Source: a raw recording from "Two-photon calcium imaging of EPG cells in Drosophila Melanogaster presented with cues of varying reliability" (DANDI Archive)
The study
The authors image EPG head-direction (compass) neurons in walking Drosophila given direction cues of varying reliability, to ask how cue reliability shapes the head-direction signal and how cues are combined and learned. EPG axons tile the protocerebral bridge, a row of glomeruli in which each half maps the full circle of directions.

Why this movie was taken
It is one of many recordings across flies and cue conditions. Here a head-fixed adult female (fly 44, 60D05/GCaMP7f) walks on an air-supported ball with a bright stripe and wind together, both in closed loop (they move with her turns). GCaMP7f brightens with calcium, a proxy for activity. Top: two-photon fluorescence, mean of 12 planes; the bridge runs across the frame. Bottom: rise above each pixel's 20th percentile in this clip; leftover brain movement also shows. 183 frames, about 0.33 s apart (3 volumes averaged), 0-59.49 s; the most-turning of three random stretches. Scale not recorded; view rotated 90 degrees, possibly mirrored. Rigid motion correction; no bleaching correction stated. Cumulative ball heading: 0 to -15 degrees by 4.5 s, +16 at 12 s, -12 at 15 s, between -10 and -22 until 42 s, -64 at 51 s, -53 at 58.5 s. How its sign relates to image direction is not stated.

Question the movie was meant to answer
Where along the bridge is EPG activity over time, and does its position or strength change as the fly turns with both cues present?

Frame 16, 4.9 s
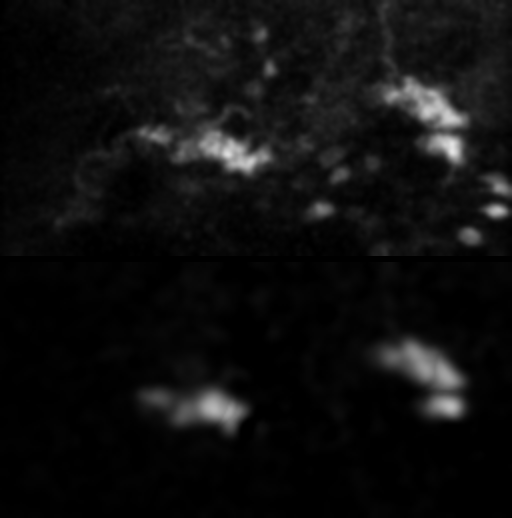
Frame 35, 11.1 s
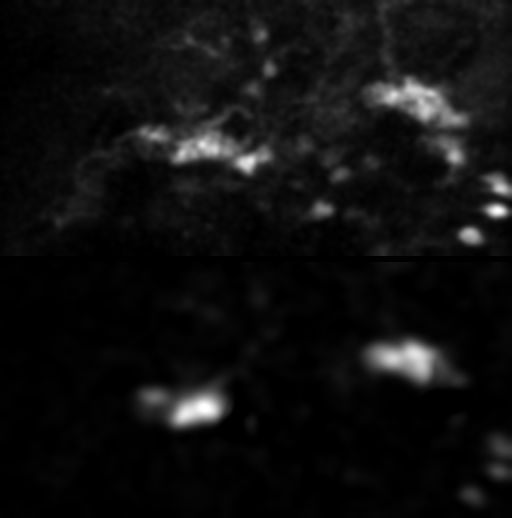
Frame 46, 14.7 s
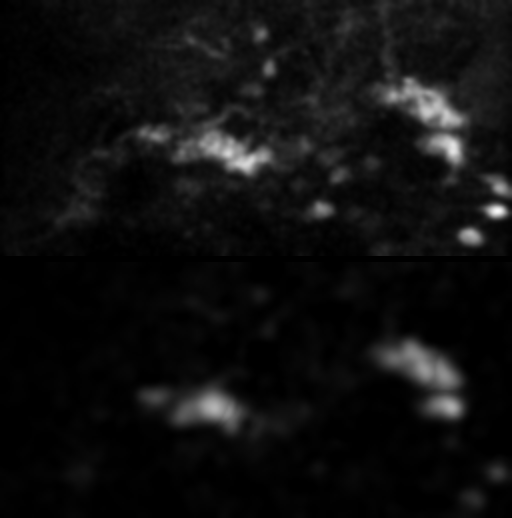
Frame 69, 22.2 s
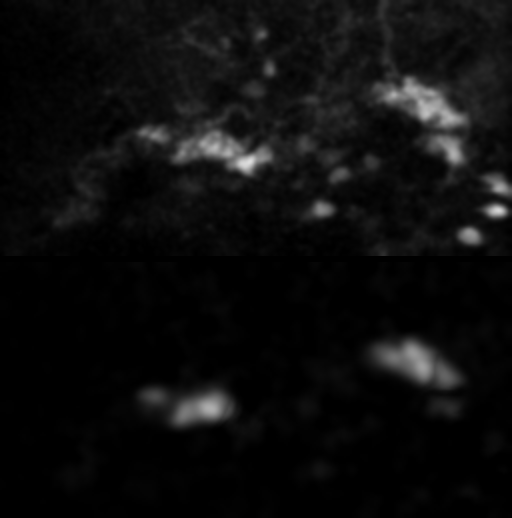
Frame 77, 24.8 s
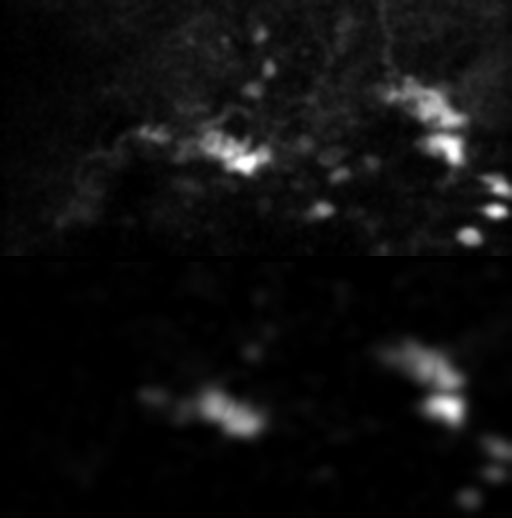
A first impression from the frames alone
Faint matched activity away from the main bump around 13.4 s and 17-18.6 s, the second episode coinciding with the unexplained change in bump position. Seen: the rise panels at 13.4, 17.0 and 18.6 s show a weak diffuse signal in the far outer left and along the inner right arm, while the main clusters stay bright. At 17.0 and 18.6 s the outer right group is also still partly raised, so much of the map is slightly active at once. It fades by about 20-22 s. The notes do not mention it. Known: each half repeats the full circle, so outer left and inner right glomeruli are a plausible matched pair; the same pair rises together during the later wraparound. Inference: broad inhibition may have relaxed briefly, widening the bump or letting a weak second focus appear just as the link between heading and bump position shifted (about 15-17.7 s). That would be a transient low-certainty state despite both cues. It is faint, and slow brain movement or the percentile baseline could contribute.

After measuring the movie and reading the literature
Fly compass glows faintly opposite its main signal
In one recording of one fly, compass cells that should be quiet because they stand for directions away from the current heading became slightly active on both sides of the brain for about eleven seconds, and there is no good evidence that this caused or marked a change in the compass setting.

EPG neurons form one bump on a ring, seen in the bridge as two matched bumps; directions far from it should be quiet. The first reader saw faint activity in the outer left and inner right bridge and suggested a brief loss of certainty tied to a change in bump position. That link failed the tests possible here; its proposed cause, weaker inhibition, could not be tested.

The faint activity is there, once, in 1 of 6 movies. The outermost left and innermost right glomeruli rise 0.31-0.32 over baseline, against 0.03 when the bump is in the same place. All 34 testable frames of the window exceed their matched frames, at every matching tolerance tried in sign. Left and right rise together (r=0.79; flank pair 0.81), and off-bridge tissue hardly changes. In-plane motion is too small. Pairing is not perfectly specific: L7-R1 covary as well as L8-R1, as expected if the whole trough rises.

It is one episode of 11.8-23.2 s, not two brief ones. It is not a second focus, since the trough is flat, nor a failing bump, since bump strength is kept. Some of the flank signal is probably ordinary bump edge: R2 is no higher at 17-19 s than at 0-3 s. Somata of cells that later brighten with these glomeruli do not clearly rise, so the somata do not confirm it.

Could processing produce it? The movie averages twelve planes and three volumes and is a one-minute excerpt. The percentile panel cannot be the cause, because raw values agree. Axial spill or movement and flicker faster than 0.33 s cannot be excluded; slower jitter was not raised.

One maximum coincides with the bump shift at 15-17.7 s. But the rise starts earlier, continues while the bump is still at 19-23 s, and is absent in a similar shift at 28-34 s; over 40 s it does not track offset speed (r=0.03, p=0.46). Heading is sampled every 1.5 s, so this test is weak, but nothing favours the link beyond one coincidence.

No prolonged episode appears in 0 of 5 other movies' worth of evidence for repetition: three movies hold four events of 4-5 frames, three of them during fast bump motion.

The nearest paper is the source: cue informativeness narrows and raises the bump, and wide bumps are remapped more readily. Mouse network gain covaries with reset speed. What remains new is one unexplained trough rise with a steady bump.

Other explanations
1. Ordinary bump edge. For: at 12-13.7 s the bump lay far outward, and L7/R2 rise at 0-3 s too (0.24, 0.38); R2 in f52-59 is not above its 0-3 s level. Against: L8/R1 near 0 at 0-3 s with the bump further out. A likely contributor at L7/R2; as the whole story about 10%.
2. Scatter or spill from bright neighbours, including axial spill in the 12-plane mean. For: L7 and R2 correlate with neighbours. Against: prediction from twelve bump glomeruli leaves +0.11 to +0.18 in L8 and R1 (sd 0.046, 0.038). About 5%.
3. Brain or depth movement. Against: registration, adjacent tissue. Depth was not tested. About 5%.
4. A rapidly flickering bump averaged within a 0.33 s frame (3 volumes) and by slow GCaMP. For: a published model predicts broadening by averaging. Against: frame-to-frame bump movement is no larger than in a quiet stretch (0.045 against 0.050). Flicker faster than a frame cannot be excluded. About 7%.
5. Percentile baseline of the rise panel. Against: raw top-panel values agree. About 1%.
6. Residue from the bump crossing the seam. Against: no crossing before 43 s. About 2%.
Behavioural state (walking) is an open cause of the best explanation: no link to coarse heading speed (r=0.21, p=0.25), forward speed missing.

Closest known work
Nearest: PMC12321575 (opened, passages). Same preparation and lab data; bump width tied to cue informativeness and remapping. What is left as new: one seconds-long trough rise within a steady two-cue block with bump strength kept.
PMC10060160 (opened, passages): mouse head-direction network gain varies under cue conflict and covaries with reset speed. Differs: mammal, imposed cue shifts, overall gain.
PMC9729112 (opened, passages): EPG bump amplitude (maximum minus minimum) rises with rotational speed and ExR2 activation. Differs: not the floor.
PMC13450861 (opened, passages): model in which fluctuations broaden the time-averaged bump. Differs: theory.
PMC5440168 (opened, passages): EPG bumps in the bridge; normalized width flat across turn velocity; slow bump-heading shifts in darkness. Differs: no trough episode in passages read.

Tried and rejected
- Second focus: flat trough profile. Uniform pedestal: R5-R7 fell.
- Motion in plane, baseline artefact, edge or spill as the whole cause.
- Link to offset, heading or bump speed: r=0.03, 0.21, 0.15; p=0.46, 0.25, 0.30.
- Bump jitter between frames: not raised.
- Prolonged episode elsewhere: 0 of 5. The detector also flagged 46.4-48.7 s in the main movie, when the bump had just crossed the ring at 15 deg/s.
- Somata as confirmation: no clear rise.
- Failures: registration in a check stopped on a library argument, rerun; a check stopped before its last part, rerun in a check.

